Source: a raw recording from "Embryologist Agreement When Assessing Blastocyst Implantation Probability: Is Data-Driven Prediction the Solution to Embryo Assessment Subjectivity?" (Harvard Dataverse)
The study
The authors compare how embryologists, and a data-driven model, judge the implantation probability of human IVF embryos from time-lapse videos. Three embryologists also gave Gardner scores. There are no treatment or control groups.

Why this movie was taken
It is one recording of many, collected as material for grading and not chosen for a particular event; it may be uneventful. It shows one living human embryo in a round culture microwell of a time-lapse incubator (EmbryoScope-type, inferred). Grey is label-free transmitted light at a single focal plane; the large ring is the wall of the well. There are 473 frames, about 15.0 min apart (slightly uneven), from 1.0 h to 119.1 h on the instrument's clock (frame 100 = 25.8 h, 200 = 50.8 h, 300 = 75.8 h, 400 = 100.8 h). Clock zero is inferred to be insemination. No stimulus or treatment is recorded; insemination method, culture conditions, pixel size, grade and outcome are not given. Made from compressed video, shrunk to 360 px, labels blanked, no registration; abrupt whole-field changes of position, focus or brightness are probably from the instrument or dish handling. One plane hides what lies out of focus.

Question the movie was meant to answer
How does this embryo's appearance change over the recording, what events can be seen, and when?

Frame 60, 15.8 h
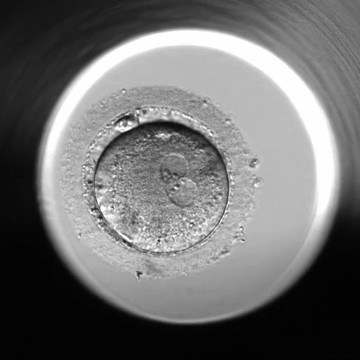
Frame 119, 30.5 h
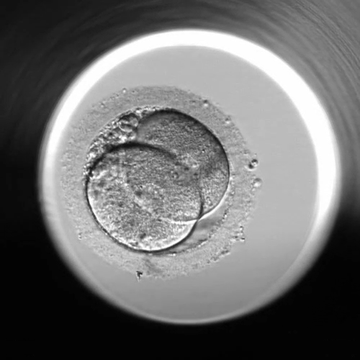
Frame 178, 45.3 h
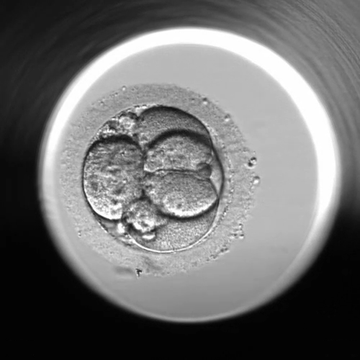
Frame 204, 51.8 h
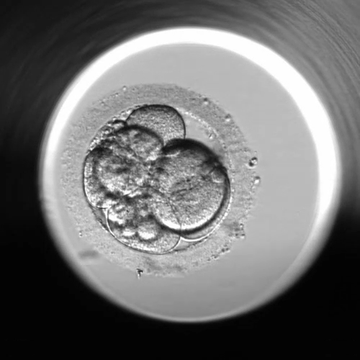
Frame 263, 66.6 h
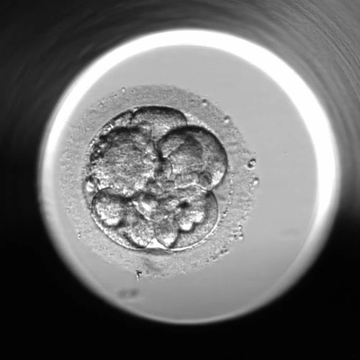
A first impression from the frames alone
The pair may be one four-cell-stage blastomere that split early or incompletely, rejoined, then divided again. Seen: between 38.0 and 45.3 h five profiles are present: the coarse cell, two paired cells, a cap beneath the zona and a broad lower rim. By eye, the pair together spans about the width of a single quarter-volume sphere (roughly 0.63 of the egg's diameter). A cell reaching from cap to rim would have to be nearly as wide as the egg, so cap and rim are more likely two cells. At 48.0 h the pair has become one rounded outline of similar overall size, and two cells are clear again by 54.8 h, each about the size expected at the eight-cell stage. Inference: one daughter of the nearer blastomere made an extra or partial cleavage near 36-38 h (one cell to three), and the two lobes rejoined when rounding for the next mitosis. This ties the possible fifth cell of note 3 to the fusion question of note 4. Known: direct cleavage to three cells and reverse cleavage are both described in human embryos and linked to chromosome errors.

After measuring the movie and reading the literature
The "split pair" is probably one undivided cell
What looked like one cell of a four-cell human embryo splitting in two and rejoining is most likely a single round cell, with the borders of two cells behind it showing through in a one-plane image.

Nuclei, focal planes and membrane labels would settle this and are not available. What follows concerns one cell in one embryo.

The first reader saw two paired lobes at the four-cell stage become one cell and then two again, and proposed an extra or partial cleavage followed by rejoining. The five profiles are real. The nearer two-cell blastomere cleaves at frames 139-140 into a coarse cell L and a cell R; the farther one at 141-142 into a cap C and a lower cell B. Front and back, and which cells are sisters, are my inference.

The two lobes lie inside one nearly circular outline in 29 of 32 frames from 156 to 187 at solidity 0.985 or more. Its size, about 85 px or 0.64 of the zygote, fits one quarter-volume blastomere. So a single outline was present about seven hours before the supposed rejoining. Enlarged, the lobes' right-hand edges cross this outline: the upper continues as C's edge, and the lower as B's rim, resolved in 7 of 12 frames. This is what two cells lying behind a third would give. The line across R weakens from -26 grey levels at frame 186 to -4.5 at 189 while B cleaves, and the rear cell was already visible through the front cell at frames 132-139. Perpendicular sister pairs are the published arrangement (PMC5081708). Projection of raw data through a single focal plane is therefore the likely source of the appearance.

Some measurements go against this. In the first three hours (frames 144-155) only 1 of 12 contours is that smooth, and R is visibly indented, so a transient furrow or fold is possible. The seam is weak just left of R, where the C/B border might continue. R rounds as the seam fades, so timing alone does not separate overlap from a fold. The triangle's texture was uninformative.

Redivision by 54.8 h was not confirmed. All 56 frames from 203 to 258 give one outline of 80-84 px, too large for an eight-cell blastomere, but only 7 of 56 reach solidity 0.985 and the values overlap an imperfect two-cell control. A cleavage is seen at frames 262-263, with one product of 67-68 px. R may have stayed undivided until 66.6 h (about 55%); the tangle at frames 188-202 could hide a daughter. A skipped or failed division is untested.

None of three other movies shows the same appearance in the frames viewed. The record is silent and the paper was not available. Reverse cleavage, including failed cytokinesis, is already described (PMC9356443). Nothing new is established.

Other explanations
1. A real incomplete furrow or surface fold in R after cytokinesis that relaxed (about 9%). For: bean shape and failed closed contours in frames 144-155; seam fades as R rounds. Against: contour closed from frame 156, about 7 h before the 'rejoining'; lobe edges continue into C and B.
2. One-to-three cleavage then fusion, the first reader's idea (about 4%). For: two lobes at 36-38 h; the pair's size fits one blastomere. Against: the same; no nucleus shown in each lobe; no redivision into two eight-cell-sized cells at 54.8 h.
3. Two complete blastomeres overlapped in depth (about 5%). For: depth is not resolved. Against: one quarter-volume outline, with L, C and B already accounting for the rest.
Separate and open: whether R divided at 48-51 h. Outlines tangle at frames 188-202 as L divides beside R, and late solidity overlaps the two-cell control. R undivided until about 66.6 h: about 55%.

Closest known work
Nearest: PMC9356443 (opened), reverse cleavage as re-fusion of separate cells or failed cytokinesis before the eight-cell stage. Same: the event the first reader proposed. Differs: re-fusion is not shown here. What is left as new: nothing established; only a possible late-dividing blastomere.
PMC5081708 (opened passages): sister pairs of human four-cell embryos lie mutually perpendicular in a tetrahedron. Same: the inferred L/R in front of C/B. Differs: no mention of borders seen through a cell in the passages read.
PMC10488943 (opened passages): irregular cleavage in 17.5% of embryos; only nucleated profiles count as blastomeres; reverse cleavage not evaluated. Here nuclei could not be assigned to lobes.
PMC9120221 (opened passages): dataset with seven focal planes, the check missing here.
PMC5575028 (search result only): tripolar mitosis and arrest.

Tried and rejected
Circle fits to C and B arcs were unstable and are not used. Averaging to count nuclei found discs only near or below the seam, not assignable to R or B. The positive control for the contour test was imperfect: in CGBE_1021 it found the re-entrant junction but did not enclose both cells. The triangle intensity/texture test was inconclusive because the fixed region included cell edges and image noise dominated. The contour of L cut its right side and was not used for volume. R's in-plane diameter rises to 92-96 px at frames 183-187 unexplained, and the frame 188-202 contours (83-101 px) mix cells, so absolute volumes are not claimed. The shading and horizontal streaks inside R may include video compression; averaging over 2-5 frames was used only to view interphase frames, and the contours and frame-by-frame seam depths at 180-207 come from single frames.

